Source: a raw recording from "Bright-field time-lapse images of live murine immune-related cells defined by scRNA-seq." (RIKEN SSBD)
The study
The depositors filmed single live mouse cells, then isolated each with an automated cell picker and profiled it by single-cell RNA sequencing, which gave its type. One set covers three cell lines (T cell, leukemia, hematopoietic progenitor), apparently imaged as a mixture (inferred from the file name); another covers primary blood CD4+ T, CD8+ T and B cells.

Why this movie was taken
It is one of many recordings pairing a cell's label-free appearance over time with its sequenced type; it was not chosen for any event. The cell of interest, near the centre, was typed as T cell line; any other cell in view is of unknown type. No treatment is recorded; medium, temperature and substrate are unknown. Greyscale bright field, one focal plane, 20x objective: brightness is optical contrast and depends on focus, not a reporter. 30 frames, 1 min apart, 0 to 29 min. The field is 32 x 32 µm, enlarged 4x from 100 x 100 pixels (0.08 µm per pixel as shown), so fine detail is limited. The crop seems re-centred on the cell each frame (inferred), so travel cannot be read and neighbours may shift artificially.

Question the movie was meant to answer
What do the cell's outline, size and internal texture look like over 29 min, and do they, or its relation to anything else in view, change?

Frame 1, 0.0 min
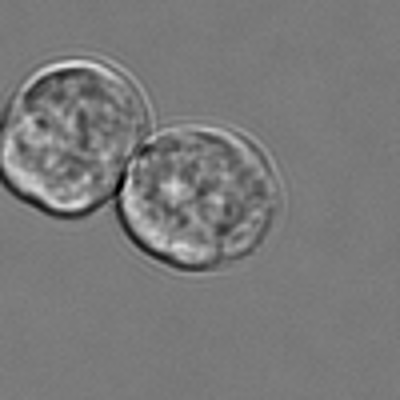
The system is a live T-line cell, near the centre, pressed against a second cell whose type is unknown. T-line cells grow in suspension: a thin actin-myosin cortex under the membrane holds them round, a large nucleus fills much of the interior, and the cytoplasm around it carries mitochondria and vesicles. When cortical tension or its attachment to the membrane changes locally, such cells can push out blebs or ruffles, and before division they typically round up. The recording asks how far outline, texture and contact vary over half an hour in a cell whose identity was later read from its RNA.

Both cells look intact, each about 12 µm across, with sharp edges and granular interiors. The T-line cell is slightly oval, and a lobe set off by a cleft at its margin, away from the neighbour, is probably a bleb or a fold of the surface. The cells meet over a short stretch, which could be adhesion, simple crowding or a recent division; one frame cannot tell. The neighbour is nearly round, with a shallow dent in its edge. It shows no clear nuclear boundary and has a dark central bar about 3 µm long. That could be condensed chromosomes seen edge-on, but the bar is short for a metaphase plate, and a nucleolus or nuclear fold would fit too.

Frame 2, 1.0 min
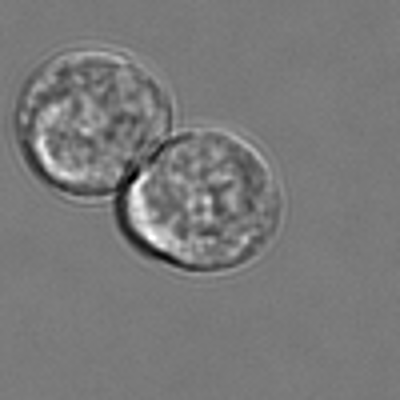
Both cells smooth their outlines within a minute. The T-line cell loses the distinct lobe and cleft on its far margin, leaving only a faint bright patch there, while the neighbour's dent disappears and it becomes almost circular. Blebs in other cells typically retract in about a minute or two as actin and myosin rebuild the cortex beneath them, so bleb retraction is plausible here. A surface fold turning out of the focal plane would look the same.

The pair also turns by roughly 10° while staying in contact. Re-centring cannot produce that, so the cells probably pivoted or rolled against each other, by drift or by their own movement. The granular texture rearranges in both, which fits rolling, organelle movement or a small focus shift.

The neighbour's dark bar is no longer recognisable. This weakens the metaphase-plate reading, since a plate usually lasts many minutes, although one tilted by rolling could be lost from view.

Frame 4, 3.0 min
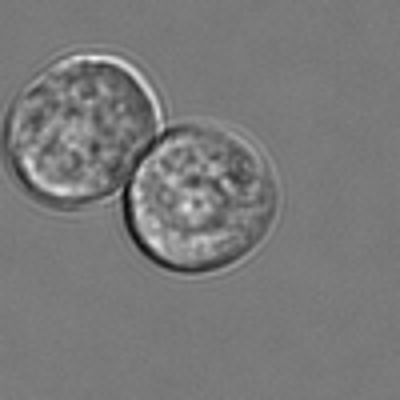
The T-line cell goes from oval to nearly circular, most clearly between 2 and 3 min, while its width stays near 12 µm. At 2 min a small notch marks the margin away from the neighbour, then disappears. Even cortical tension around the cell would pull it toward a sphere, so small surface irregularities relaxing under actin-myosin tension is a plausible cause. The heavy shaded rim on the side near the neighbour thins at the same time, but a slight tilt or focus change could do that too.

Inside, a cluster of bright granules near the cell's centre stays recognisable from 1 to 3 min, turning only about 10°, and by 3 min a dark arc partly surrounds it. An oval cell rolling end-on would have swapped this view for another, so real rounding is the likelier reading. The arc is perhaps the nuclear edge, though vesicles are also possible.

The cells stay attached along roughly 6 µm and pivot a few degrees. The neighbour's face is now visibly flattened there, which fits adhesion or pressing, but the contact has not clearly lengthened. Neither cell shows a division furrow.

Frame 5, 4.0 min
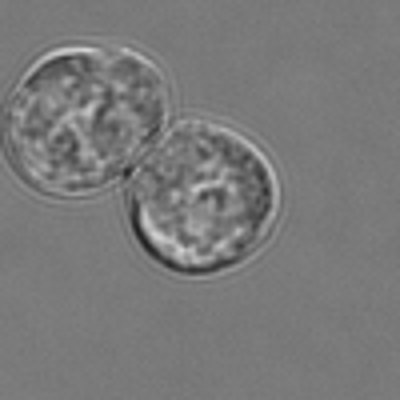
The two cells now share a nearly straight boundary. At 3 min the T-line cell still bulged slightly toward its neighbour behind a heavy dark rim; now its own face is flattened too. Where soft cells meet, similar pressure and cortical tension on both sides favour a flat interface, so the pair may be settling into a more evenly balanced contact. Adhesion is possible but not shown: the contact remains about 5–6 µm long and the cell centres come no closer. Rolling or a focus shift could also thin that rim.

Away from the contact, the T-line cell loses some of its roundness, with a blunt corner on its far side, so the near-circular shape was brief. The neighbour gains a small notch or gap in its outer edge, perhaps a surface fold.

Both interiors rearrange. The neighbour shows branching bright lines between darker patches, possibly folds of a lobed nucleus, while the T-line cell's central granule cluster can no longer be followed with confidence. Rolling or refocusing could expose different planes, so this need not mean organelle transport.

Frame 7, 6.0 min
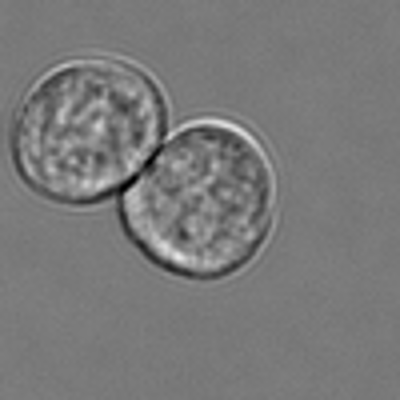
The two cells seem to settle more closely against each other as both round up. Their centres draw together by roughly 0.5–0.8 µm, yet the flat boundary between them lengthens little, if at all, remaining about 5–6 µm. Adhesion pulling the surfaces together could do this, as could external crowding or one cell riding slightly above or below the other. The boundary darkens at one end by 5 min and along most of its length by 6 min, but focus affects that contrast, so it is no measure of adhesion strength.

The neighbour's notch is gone by 5 min, but the cell now carries a low pale lobe beside the contact, roughly 5 µm long and up to 1 µm high, outside a heavy dark inner line. Membrane lifted off its cortex would look like this, so it is perhaps a bleb, though a fold or tilted rim is possible. By 6 min the dark line lies close under a smooth rim and the neighbour is nearly round.

The T-line cell loses the blunt corner on its far side, and at 5 min is briefly angular beside the contact before its free surface becomes smoother. Such small, reversible deformations in both cells fit a living cortex that relaxes under tension, though rolling remains possible. The pair's axis shows no net turn. Neither interior resolves a nucleus, and neither cell shows a furrow.

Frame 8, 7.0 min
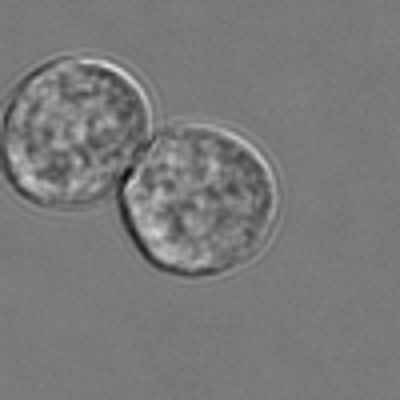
The pair loosens again without separating. The cell centres move apart by about 0.5–0.8 µm, back to roughly 11 µm, and the shared boundary shortens slightly, to roughly 4–5 µm. The closer settling noted at 6 min was therefore transient. That argues against steady, progressive adhesion and fits two soft cells held loosely together that shift or ride up and down against each other. The boundary's continuous dark line breaks up, staying heavy at only one end, perhaps because the surfaces have partly parted or one cell has tilted. The neighbour's rim shading changes too, so focus or tilt contributes.

The T-line cell loses its round outline: its free edge next to the contact straightens, leaving a blunt corner where the two meet, and the cell becomes slightly oval. Uneven cortical tension or a pull from the contact could do this. Rolling is less likely, because the granules inside the T-line cell stay partly recognisable and turn only about 5°. The neighbour stays nearly round, but its interior rearranges. No nucleus is resolved and there is no furrow.

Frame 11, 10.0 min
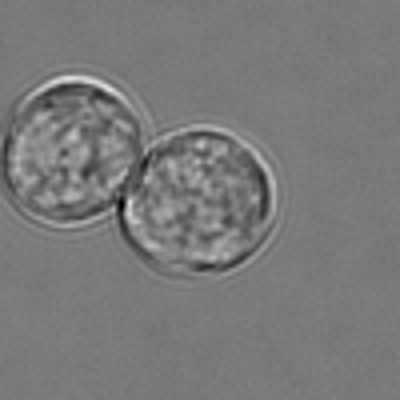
The pair rocks on its contact without parting, which supports the earlier reading of two soft cells loosely held together. The line joining their centres swings about 6–8° one way by 8 min, back by 9 min and roughly 10° the first way by 10 min, while the spacing stays near 10.5–11 µm and the shared edge near 4–5 µm. Reversals like these fit jostling by fluid or small cortical movements better than directed crawling.

The T-line cell stays angular beside the contact at 8 min, shows a flattened free edge and a blunt shoulder at 9 min, then becomes smoother and rounder by 10 min. Cortical tension relaxing local irregularities could explain this, as could rolling.

The neighbour develops a strong crescent along its far edge at 8 min, which shrinks to a patch by 9 min and is gone by 10 min. This could be a brief surface bulge or a tilt. Its slightly smaller look at 10 min comes with reversed rim shading, so focus, not volume loss, may explain it. Neither cell shows a furrow or a clear nucleus.

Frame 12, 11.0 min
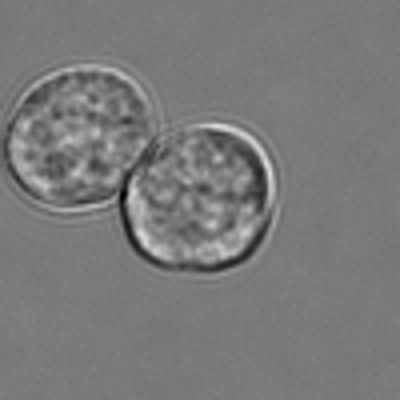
The pair keeps rocking on its contact, now turning back by roughly 5°, opposite to its swing of the previous minute, while the cell centres stay about 10.5–11 µm apart. Another reversal within a minute fits jostling better than directed movement. The shared edge is perhaps slightly longer, at about 5 µm. At one end of it, the T-line cell's outline fades into fine speckle beside the neighbour, so one cell may be tucked slightly over the other there, although blur alone could look the same.

The T-line cell remains nearly round, with a shallow dent in its free margin near where its rim was already broken at 10 min. A local difference in cortical tension or a surface fold could cause this, but the heavier, lopsided rim shading also suggests tilt or refocusing.

The neighbour regains its earlier width and becomes slightly oval, which supports focus or rolling, not volume loss, as the cause of its smaller look at 10 min. Its streaky interior turns evenly mottled, as a different plane would. Neither cell shows a furrow or a clear nucleus.

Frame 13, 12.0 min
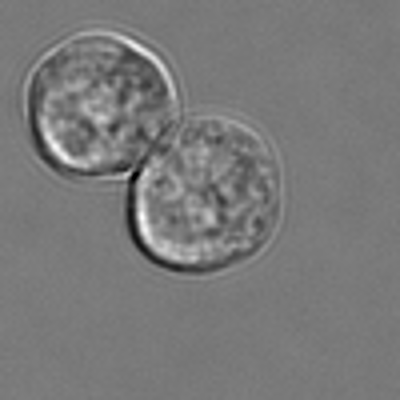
The pair makes its largest one-minute turn so far, with the neighbour swinging about 14° around the T-line cell. The two stay joined along roughly 5–6 µm, and their centres remain about 11 µm apart. A contact that survives this turn without clearly lengthening or shrinking fits cells held together loosely enough to roll or slide, whether by weak adhesion or by being jostled together. Re-centring cannot create the turn, but the driver, fluid motion or cell movement, remains unknown.

The T-line cell smooths away the shallow dent on its free margin within the minute, so that dent was short-lived. Cortical tension could have relaxed it, or rolling hidden it. The neighbour becomes more angular, with flattened stretches on its free side, perhaps from uneven cortical tension.

Where the outlines blurred at one end of the contact, they still fade into each other, so slight overlap remains plausible. Rim shading changes in both cells, so tilt or focus contributes. Neither shows a furrow or clear nucleus.

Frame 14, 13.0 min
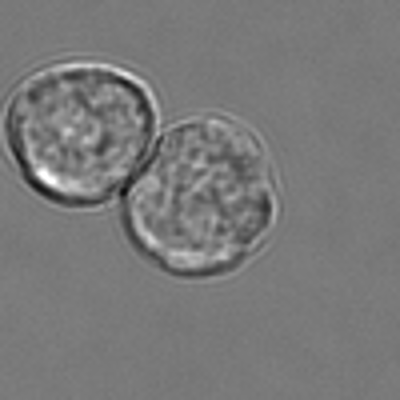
The T-line cell's surface turns uneven after a minute of being smooth. A low bulge stands out on its far side beside a shallow indentation, and a second slight dent appears along its lower free margin. Small blebs or folds, formed where cortical tension or membrane attachment varies locally, would explain this. Because these features appeared between two frames, their growth was not seen, and rolling could have brought existing ones into profile. The cell's overall size is little changed.

The pair swings back by about 13°, undoing most of the turn of the minute before, while its shared edge stays about 5–5.5 µm and the centres about 10.5–11 µm apart. The neighbour's interior stays recognisable and turns by about the same angle as the pair's axis. The neighbour therefore moves round with the contact as one body, without rolling along it, as expected if the two surfaces hold together or the whole pair is swung by the fluid.

Both outlines can now be followed along most of the contact, which weakens the suggestion that one cell is tucked over the other, although a focus or tilt change could also sharpen them. The neighbour loses most of its flattened stretches and becomes a smoother, slight oval. Neither cell shows a furrow or a clear nucleus.

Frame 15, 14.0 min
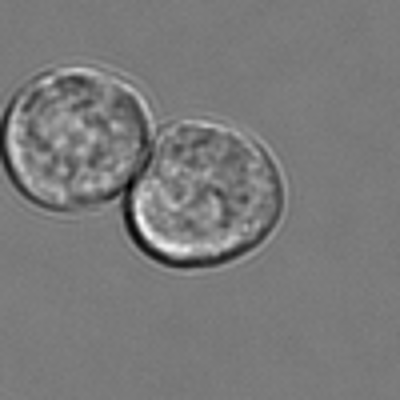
The T-line cell smooths its surface again within the minute: the far-side bulge and both shallow dents are gone, and its free margin becomes one continuous curve. Contraction and rebuilding of the actin-myosin cortex could have retracted small blebs or folds this quickly, though rolling could have carried them out of profile. The cell does not become spherical. It is now egg-shaped, about 12.5 by 12 µm, with its narrower end pointing away from the neighbour. Uneven cortical tension or a new viewing angle would explain this, and one narrowed end is not enough to call it polarised for crawling.

The pair turns only about 5°, so the fast swing out and back of the last two minutes has eased. The centres sit about 11 µm apart, and the clearly defined shared edge shortens to perhaps 4–5 µm, within its earlier range. The neighbour becomes nearly round while its interior mottling stays recognisable, turned by about 5°, so it has probably rounded up without rolling to a new face. The T-line cell's interior does rearrange as its rim shading shifts, so tilt or focus contributes there; a dark hook inside it may be a nuclear fold. Neither cell shows a furrow.

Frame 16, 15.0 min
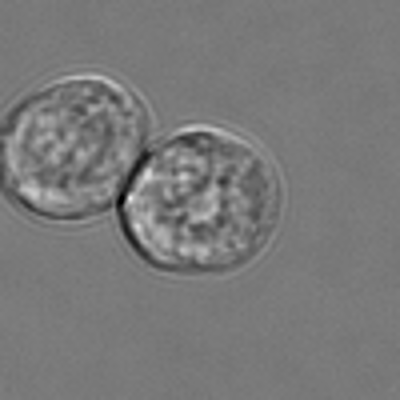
The T-line cell reshapes where it meets its neighbour. Its face there becomes nearly straight, and a distinct corner forms at one end of the contact, while the narrow far end seen at 14 min broadens into a smooth curve. That reversal supports not calling the earlier egg shape polarised. A corner like this could form where cortical tension on the free surface meets a flattened contact, or where adhesion pins the edge; rolling could also bring it into profile.

The shared edge is now a continuous dark line about 5 µm long, somewhat longer than at 14 min but within its earlier range, and the centres stay about 11 µm apart. The pair barely turns, so its rocking has paused.

The neighbour loses its near-circular outline: one free side flattens, and its far margin shows a small step or gap, perhaps a fold or bleb, though the field edge cuts it off. Thinner rims and altered interiors in both cells suggest some focus or tilt change. Neither shows a furrow or clear nucleus.

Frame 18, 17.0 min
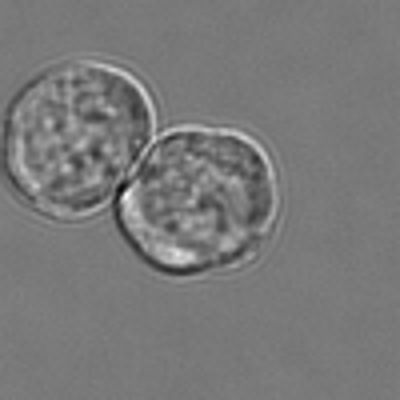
The T-line cell probably pushes out a new bleb. At 16 min its far end is blunt and its lower margin slightly scalloped. By 17 min a thin, pale lobe, roughly 4 µm long and under 1 µm high, lies outside a dark inner line on its lower far side. In other cells, blebs form when pressure lifts membrane off weakened or detached cortex, and this line could be cortex left beneath one. A fold rolled into view would look similar. The upper free margin also gains a shallow dent, so the surface is again uneven.

A smoother, pale band now follows the margin from the contact, perhaps organelle-poor cytoplasm beside the nucleus, but lopsided shading could create it.

The neighbour loses its flattened side and step and rounds up, yet by 17 min it too carries a low pale crescent outside a dark inner line, along its lower free side. This may be another shallow bleb, though edge optics could produce so thin a rim.

The contact stays about 5 µm long, its dark line breaking up and becoming mostly pale as focus or tilt shifts, and the pair turns only about 5°. Neither cell shows a furrow.

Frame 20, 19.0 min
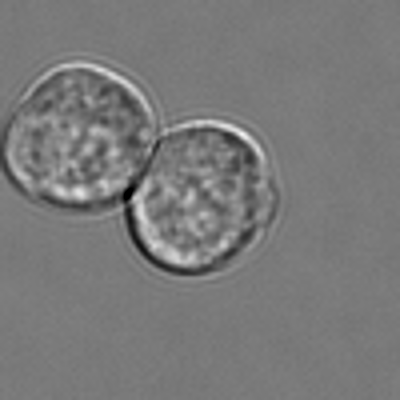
The T-line cell's far side stays active, and the bleb reading from 17 min gains support, though not proof. By 18 min the pale lower lobe no longer stands out; only a speckled patch remains there, while the upper margin loses its dent and straightens into a blunt shoulder. By 19 min that margin is smoothly curved, and a thin-edged lobe, roughly 4 µm long and 1 µm high, stands out on the far side outside a dark inner line. Membrane lifted off its cortex would look like this. The new lobe sits about 40–50° further round the margin than the earlier one. The cell did not turn that far: its interior stays recognisable from 17 to 19 min, rotating only about 10° one way and then back. It is therefore either a separate bleb or the earlier one spreading sideways as cortex detaches ahead and re-forms behind.

The contact remains about 5 µm long, with little net turn and centres still about 10.5–11 µm apart, so the surface activity does not loosen the pair. Its dark line returns. The neighbour's pale lower crescent is broader and fainter at 18 min and gone by 19 min, when its free side is angular. Shading changes suggest slight tilt or focus shifts. Neither cell shows a furrow.

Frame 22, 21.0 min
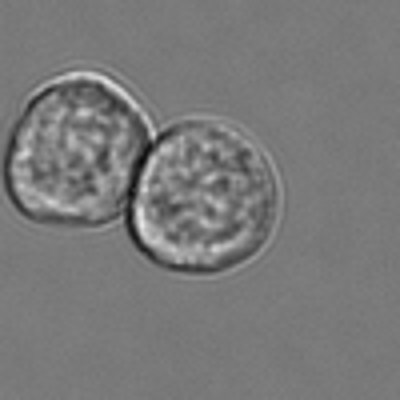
The T-line cell takes back the thin lobe on its far side and returns to a smooth, nearly circular outline. The lobe is gone by 20 min, leaving that side slightly blunt, and by 21 min the margin there is one continuous curve. With its appearance after 18 min, this brackets the lobe's visible life to under two minutes, which fits a bleb recaptured as actin-myosin cortex re-forms beneath it. The granules inside stay recognisable, turned by only about 5°, from 19 to 20 min, while the lobe disappears, so rolling is an unlikely cause. Refocusing matters more by 21 min, when the cell's bright upper rim fades and its interior changes.

The neighbour deforms instead. At 20 min a low, pale bulge with a small step marks its lower free side, possibly a bleb. By 21 min that has given way to a flattened lower margin and blunt corners, and the rounder T-line cell presses a gently convex face against it. The neighbour's interior stays recognisable throughout, turning by no more than about 5° per minute, so its outline is really changing shape and not being carried into a new view. Higher cortical tension in the T-line cell could flatten the shared face.

The contact is perhaps slightly longer, at 5–6 µm, with centres about 10.5 µm apart and a turn of only about 6°. Neither cell shows a furrow.

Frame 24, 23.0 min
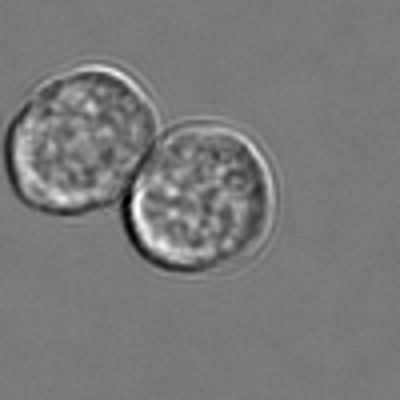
The two cells swap which one yields at the contact, so neither is consistently the stiffer. At 22 min the neighbour regains a rounded lower margin and pushes a convex face toward the T-line cell, whose own face flattens. By 23 min the interface is nearly straight again. This weakens the 21 min suggestion that the T-line cell has higher cortical tension. The neighbour's interior remains recognisable through both minutes, turning about 5° one way and 10° back, so it has not rolled to another face, and brief changes in cortical tension or pressing fit better than tilt. The contact shortens slightly, then returns to about 5 µm, with centres still 10–10.5 µm apart and a net turn of about 5°.

The T-line cell's upper free margin straightens to a blunt far-side corner at 22 min, then rounds up by 23 min. A very thin pale rim lies outside a dark inner line on its lower far side in both frames, perhaps a low bleb, though edge optics could produce it. A ring about 1.5–2 µm wide appears inside at 23 min, possibly a vesicle or a nuclear feature.

The neighbour's upper free margin flattens and its dark rim breaks by 23 min, perhaps a bleb or fold. Neither cell shows a furrow.

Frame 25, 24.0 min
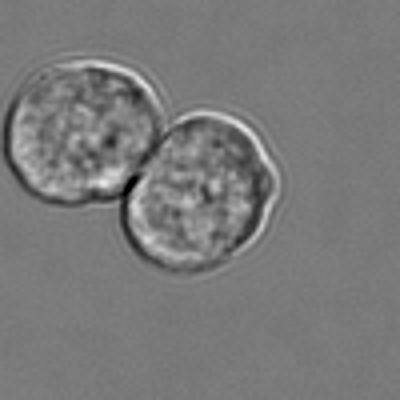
The T-line cell pushes out the most distinct surface bulge of the recording. It is a pointed lobe on the far side, roughly 4 µm wide at its base and 1 µm high, standing outside a dark inner line with a shallow dent beside it. Membrane lifted off its cortex by internal pressure would look like this, and the inner line could be cortex left behind. Because the lobe clearly alters the outline, edge optics alone cannot explain it, but a fold rolled into profile could. The thin pale rim lower on the same side no longer stands out, so that low lobe may have drawn in or shifted sideways into this one.

At the contact, the T-line cell's face flattens and the shared edge lengthens slightly, to perhaps 5.5–6 µm, still within its earlier range. The centres stay about 10–10.5 µm apart with almost no turn, so the pair need not roll in the image plane for the surface to deform.

The neighbour's upper margin rounds up, and a small notch marks its lower edge near the contact. Neither cell shows a furrow.

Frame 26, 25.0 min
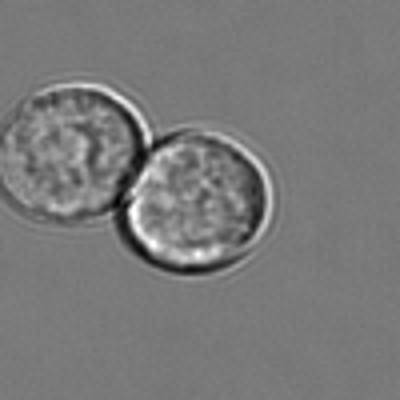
The T-line cell loses the pointed lobe from its far side, and the dent beside it, leaving one smooth curve there. The lobe was absent at 23 min and gone by 25 min, so it was visible for less than two minutes, much like the earlier far-side lobe. This second short-lived protrusion fits a bleb being drawn back as actin-myosin cortex rebuilds under its membrane, although the retraction itself fell between frames. The cell is now a slight oval, about 12 by 11.5 µm. Its heavier, lopsided rim shading means that tilt or refocusing could have hidden the lobe and made the cell look smaller.

The contact stays about 5 µm long and the centres about 10.5 µm apart, with a turn of only about 4°, so losing the lobe does not visibly disturb the pair. The neighbour's lower notch softens, and a curved dark streak about 3 µm long appears inside it, perhaps a nuclear fold exposed in a new plane. Neither cell shows a furrow.

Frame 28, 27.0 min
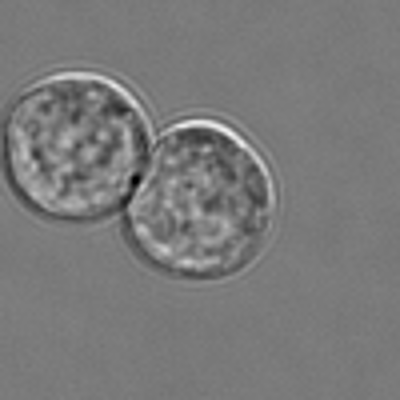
The T-line cell reshapes against its neighbour, flattening its contact face and becoming longer parallel to the contact than across it, about 12.5 by 11.5–12 µm. It was nearly equal in both directions at 26 min, after being slightly wider across the contact at 25 min. Pressing against the neighbour under cortical tension could cause this, as could rolling of a slightly oval cell. The smaller look at 25 min therefore did not last, which supports tilt or focus over lasting volume loss.

At 26 min a thin pale fringe lies outside a short dark inner line on the lower far side, possibly another low bleb. By 27 min the outline there is smooth again.

The contact remains about 5–5.5 µm long, with almost no turn and centres about 10.5 µm apart. Its dark line shrinks to a spot and short streak, so optics shift without the cells parting. The neighbour rounds up and loses its curved streak, weakening the case for a stable nuclear fold. Neither cell shows a furrow.

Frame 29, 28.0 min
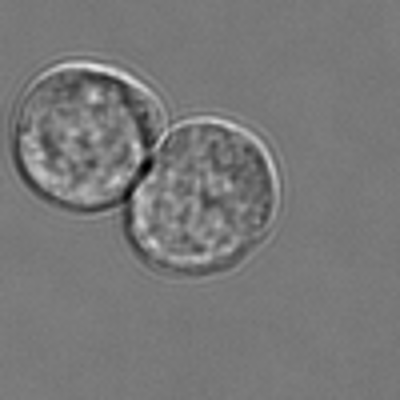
The neighbour pushes out the largest surface bulge of the recording, surpassing the T-line cell's pointed lobe at 24 min. A broad lobe, roughly 6–7 µm long and 1.5–2 µm high, swells between its upper margin and the contact, its outer edge continuous with the cell's own rim. A dark line beneath it follows the rounder cell body. Membrane lifted off its cortex by internal pressure would look like this, with the line marking cortex left behind. Fine speckle inside suggests some cytoplasm has flowed in. A broad ruffle, or a fold exposed by rolling, remains possible, and dark patches near there at 27 min may have foreshadowed it.

The lobe rests against the T-line cell, extending the shared edge to about 6–6.5 µm; centres stay about 10.5–11 µm apart, with little turn, so the bodies have not drawn closer.

The T-line cell gains a low, pale bulge beside a shallow dent on its lower far side, perhaps another small bleb. Neither cell shows a furrow.

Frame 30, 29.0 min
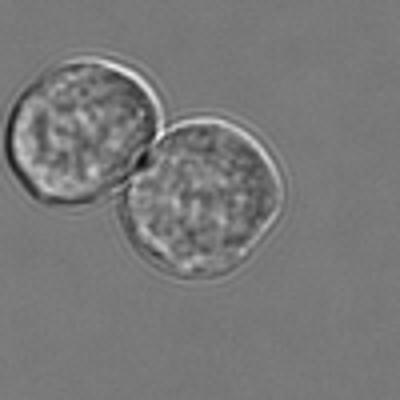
The neighbour no longer shows a separate lobe. The dark line beneath the lobe is gone and mottled interior now reaches the rim, yet the outer edge there has hardly drawn back. If it was a bleb, the cell body probably flowed in as the old cortex under it broke down and a new one formed outside, rather than the membrane being pulled back. Rolling or refocusing could also hide the line. The neighbour's opposite side gains a flattened stretch and a blunt corner.

The T-line cell also becomes angular: its lower far-side dent and bulge give way to a straight edge ending in a corner, while a thin pale rim lies outside a dark line on its lower side nearer the contact, perhaps another low bleb.

The shared edge stays about 6 µm and the centres about 10.5–11 µm apart, with little turn. Over 29 min both cells keep deforming reversibly while remaining in contact, without clear lasting growth, and with no furrow seen.

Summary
A T-line cell normally lives in suspension, held round by a thin actin-myosin cortex; local changes in cortical tension or membrane attachment can dent it or raise blebs. This cell stayed intact and roughly 11.5–13 µm across, touching a similar-sized neighbour of unknown type throughout. It rounded up by 3 min, became angular at 7–9 min, was egg-shaped at 14 min and had a straight edge with a corner at 29 min. Each earlier change reversed within minutes.

Thin lobes stood out on its far side at 17, 19 and 24 min, the last two visible for under two minutes, which fits bleb retraction (1–2 min in other cells, PMC4632591). The neighbour raised a low lobe beside the contact at 5 min and a larger one there at 28 min that was no longer separate at 29 min. The pair rocked back and forth, swinging about 14° one way at 12 min and back at 13 min, but the contact mostly stayed 4–6 µm long and the centres 10–11 µm apart. Rolling and focus shifts could mimic many of these changes, but not all: where an interior could be followed, it turned by only about 15° or less per minute while the outline changed.

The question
The movie answers partly. Outline is answered best: the cell is round to slightly oval with repeated, reversible lobes, dents and corners (0, 3, 14, 19, 24 and 29 min). Size shows no clear lasting change; the smaller look at 25 min did not last, and volume cannot be measured in one plane. Texture stays granular. It can be matched between some frames (the T-line cell at 1–3, 17–20 and 28–29 min, the neighbour at 17–23 min) but changes too much elsewhere to follow organelles throughout; the ring at 23 min and the hook at 14 min remain unidentified. The relation to the neighbour changes in angle and interface shape, but contact persists in every frame, and the roughly 6 µm at 28–29 min is within its earlier range. No furrow appears. What drives these changes is not answered.

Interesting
1. The T-line cell's clearest lobes (19, 24 min) formed away from the contact. The free cortex might be weaker there, or contact might suppress blebbing, though the neighbour's largest lobe formed beside the contact. Contact is not needed for such activity: two T-line cells filmed alone in the same dataset also raise lobes, dents and corners. I am fairly confident of the lobes, and more inclined to call the 19 min one a bleb because the interior hardly turned; the bias is unsure, since lobes at the contact are harder to see. Fast three-dimensional imaging of membrane and F-actin, with myosin inhibition and more single-cell controls, would test it.

2. The pair survived repeated turns without clearly losing contact length, and at 13 min the neighbour turned with the pair's axis, not along the contact. Weak adhesion, incomplete separation after division or crowding could explain this. Persistence is clear; its cause is unknown. Gentle flow or optical tweezers, adhesion blocking, lineage tracking and sequencing the neighbour could separate these.

3. The neighbour's lobe kept its outer edge while the inner line vanished (28–29 min). Cytoplasm may have filled a bleb as new cortex formed outside and the old one was broken down, as described in Dictyostelium (PMC12699424). Confidence is low from two frames; second-scale imaging of cortex and membrane markers would test it.

